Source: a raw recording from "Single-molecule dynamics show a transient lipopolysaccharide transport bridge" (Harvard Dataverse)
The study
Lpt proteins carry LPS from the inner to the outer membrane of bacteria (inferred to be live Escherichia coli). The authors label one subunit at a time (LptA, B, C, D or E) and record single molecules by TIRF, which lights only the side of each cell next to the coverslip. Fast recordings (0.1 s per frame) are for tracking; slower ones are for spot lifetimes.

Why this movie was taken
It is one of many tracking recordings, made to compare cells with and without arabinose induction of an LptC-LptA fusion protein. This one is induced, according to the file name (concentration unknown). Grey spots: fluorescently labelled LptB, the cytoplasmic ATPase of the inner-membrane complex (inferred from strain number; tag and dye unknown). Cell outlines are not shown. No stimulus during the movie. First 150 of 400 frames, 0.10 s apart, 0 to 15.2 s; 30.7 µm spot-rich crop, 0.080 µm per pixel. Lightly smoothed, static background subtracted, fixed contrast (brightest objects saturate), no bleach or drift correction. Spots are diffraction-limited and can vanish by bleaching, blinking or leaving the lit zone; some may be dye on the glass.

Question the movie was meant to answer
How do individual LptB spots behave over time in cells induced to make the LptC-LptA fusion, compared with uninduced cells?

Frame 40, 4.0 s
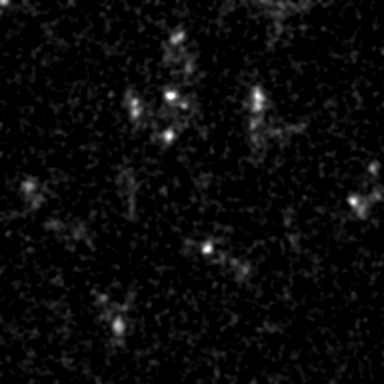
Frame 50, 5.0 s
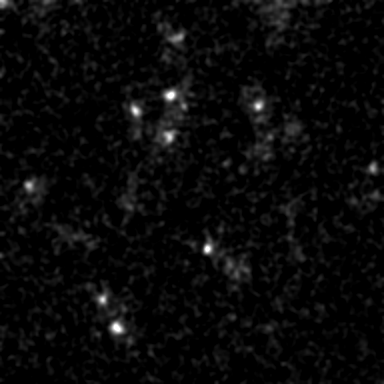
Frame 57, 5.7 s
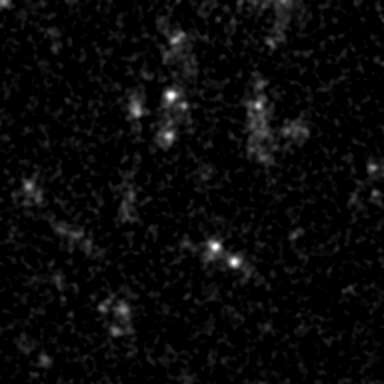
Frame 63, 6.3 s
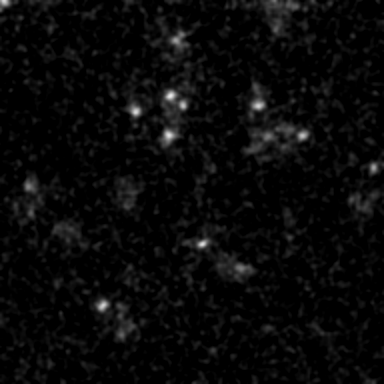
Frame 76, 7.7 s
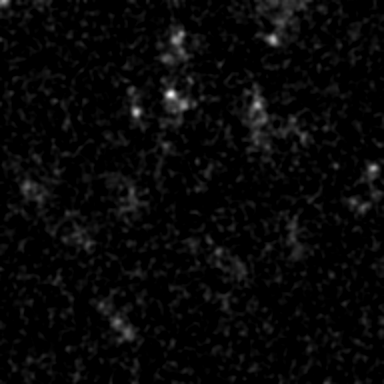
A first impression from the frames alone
One LptB appears to change from held to drifting without ever going dark. This LptB keeps its site from about 3.7 to 5.3 s, then shifts about 0.6-0.7 µm toward mid-cell and turns back by about 1 µm, staying resolvable until 6.3 s. Most other holds end in darkness and cannot separate release from bleaching. Here signal continuity makes a change of mobility state in one molecule likely, perhaps an LptB2FG complex leaving its bridge but keeping LptFG. The start overlaps with another LptB condensing about 2 µm away at 5.6-5.7 s, so replacement or identity exchange must be excluded.

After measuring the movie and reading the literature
One held LptB spot starts moving while visible
One fluorescent LptB spot, out of about 20 held spots followed in this movie, sat still for about 1.8 seconds and then wandered for about 0.9 second without disappearing; it is probably one molecule letting go of an unseen anchor, but a chance swap of two molecules is not excluded.

What cannot be tested comes first. Nothing in this movie marks a bridge, LptF/G or molecular identity, so the cause of the hold and whether one molecule made the whole track are inferences. The event is one of 20 held tracks in the main movie, picked after the fact from a spot-rich crop covering 150 of 400 frames.

What is seen: one LptB spot near a cell end stays put in frames 37-54 (about 1.8 s), with scatter of about 0.04 µm per axis. It then moves 0.65 µm toward mid-cell by frame 58 and turns back 1.04 µm by frame 63, past its starting point. Two diffusion constants fit far better than one (2dLL 45 against at most 10 in 30 simulations), switching at frame 54 from near zero to 0.13-0.18 µm²/s. Field drift is absent. Smoothing, enlargement and static background subtraction cannot create such a path. Saturation does hide brightness steps, and the flat TIRF projection hides movement in depth.

One molecule? Probably, at about 70% through frame 59. Brightness is steady across the release, there is no gap, and the other LptB is 2.0-3.6 µm away and separately visible. Evidence against: brightness halves at frame 60 and recovers; a faint peak lies 1.2 µm away in frame 54; mobile spots visit this pole repeatedly. New tracks start near held sites often enough that, over 20 held tracks, a chance hand-over somewhere in the movie is plausible, although at this site such starts occur about once per hundred frames. The diffusion test cannot separate release from a swap.

Repeat: no confirmed case in 5 other movies. The search recovered 88 of 90 bright implanted copies and, in the main movie, this event alone in the forward direction. Elsewhere it gave 7 forward hits, four viewed and unconvincing and three unviewed, and 7 time-reversed hits, so its hits are not specific in crowded fields. Nothing follows about fusion induction or about how rare release is.

Meaning: loss of immobility is shown for this spot. Leaving an LPS bridge is a reasonable guess; polar trapping or non-specific arrest would look the same. The source paper could not be opened; its title already calls the bridge transient. The nearest paper opened, PMC9997658, reports the same kind of within-track switching for other E. coli envelope proteins over thousands of tracks. What is left is a single LptB example of expected behaviour, of low to modest interest.

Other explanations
1) Coincidence: the held molecule bleached and a mobile one took over within about a frame (about 25-30%). For: new tracks of at least 6 frames start within 0.4 µm of held sites at 0.007-0.026 per frame; with a 3-frame window and 20 held tracks that predicts roughly 0.4-1.6 chance hand-overs in this movie, though an overestimate because broken tracks count as new. Against: at this site only about one such start in roughly 120 other frames, and brightness, starting point and timing all match. 2) Takeover by the LptB condensing at frame 56: rejected at the release, since both spots are visible 2.0-3.6 µm apart. A swap with some other molecule at frame 60 is not excluded. 3) Stage drift: rejected. Local cell rocking: unlikely, not measured directly. 4) Non-bridge hold (polar trapping, cell-wall or non-specific arrest): not excluded. 5) One diffusion constant: rejected. 6) Axial motion: TIRF is a flat projection, so slow movement in z at the curved pole could explain the dimming at frames 59-60 and the loss at 64; it would not create the sideways track.

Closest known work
Nearest opened: PMC9997658 (ExTrack; passages): TIRF single-molecule tracks of E. coli envelope proteins (PBP1b, RodZ) switching between immobile and diffusive states within tracks. Same kind of event; differs in protein, a shorter hold (long-lived PBP1b state about 0.5 s against about 1.8 s here) and thousands of tracks against one. Left as new: only one example with LptB. PMC10842706 (source; not openable): same protein, transient bridges by title. PMC5147803 (opened, passages): TonB confined to a region about 0.27 µm in radius in the E. coli inner membrane; a baseline, not release. PMC11898776 (opened): only cites the Lpt bridge work. PMC12738788, PMC11458178 (opened) and PMC13742822 (opened, abstract only): structure or spectroscopy; the passages found no tracking. PMC7089770 (PBP2 tracking; not opened).

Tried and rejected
Drift from single fixed spots was unstable (SD 1-5 px); block phase correlation was used. The loose event search gave many hits elsewhere, mostly jitter of long bright or edge objects. The strict search proved non-specific in crowded movies: 7 forward and 7 backward hits in five movies. An induced/uninduced rate was not computed: one clean event, three unviewed candidates in an uninduced movie, and the record warns that counts are not comparable. Counting dyes by brightness steps was not possible because of saturation. Only 30 null simulations were run per change-point test.

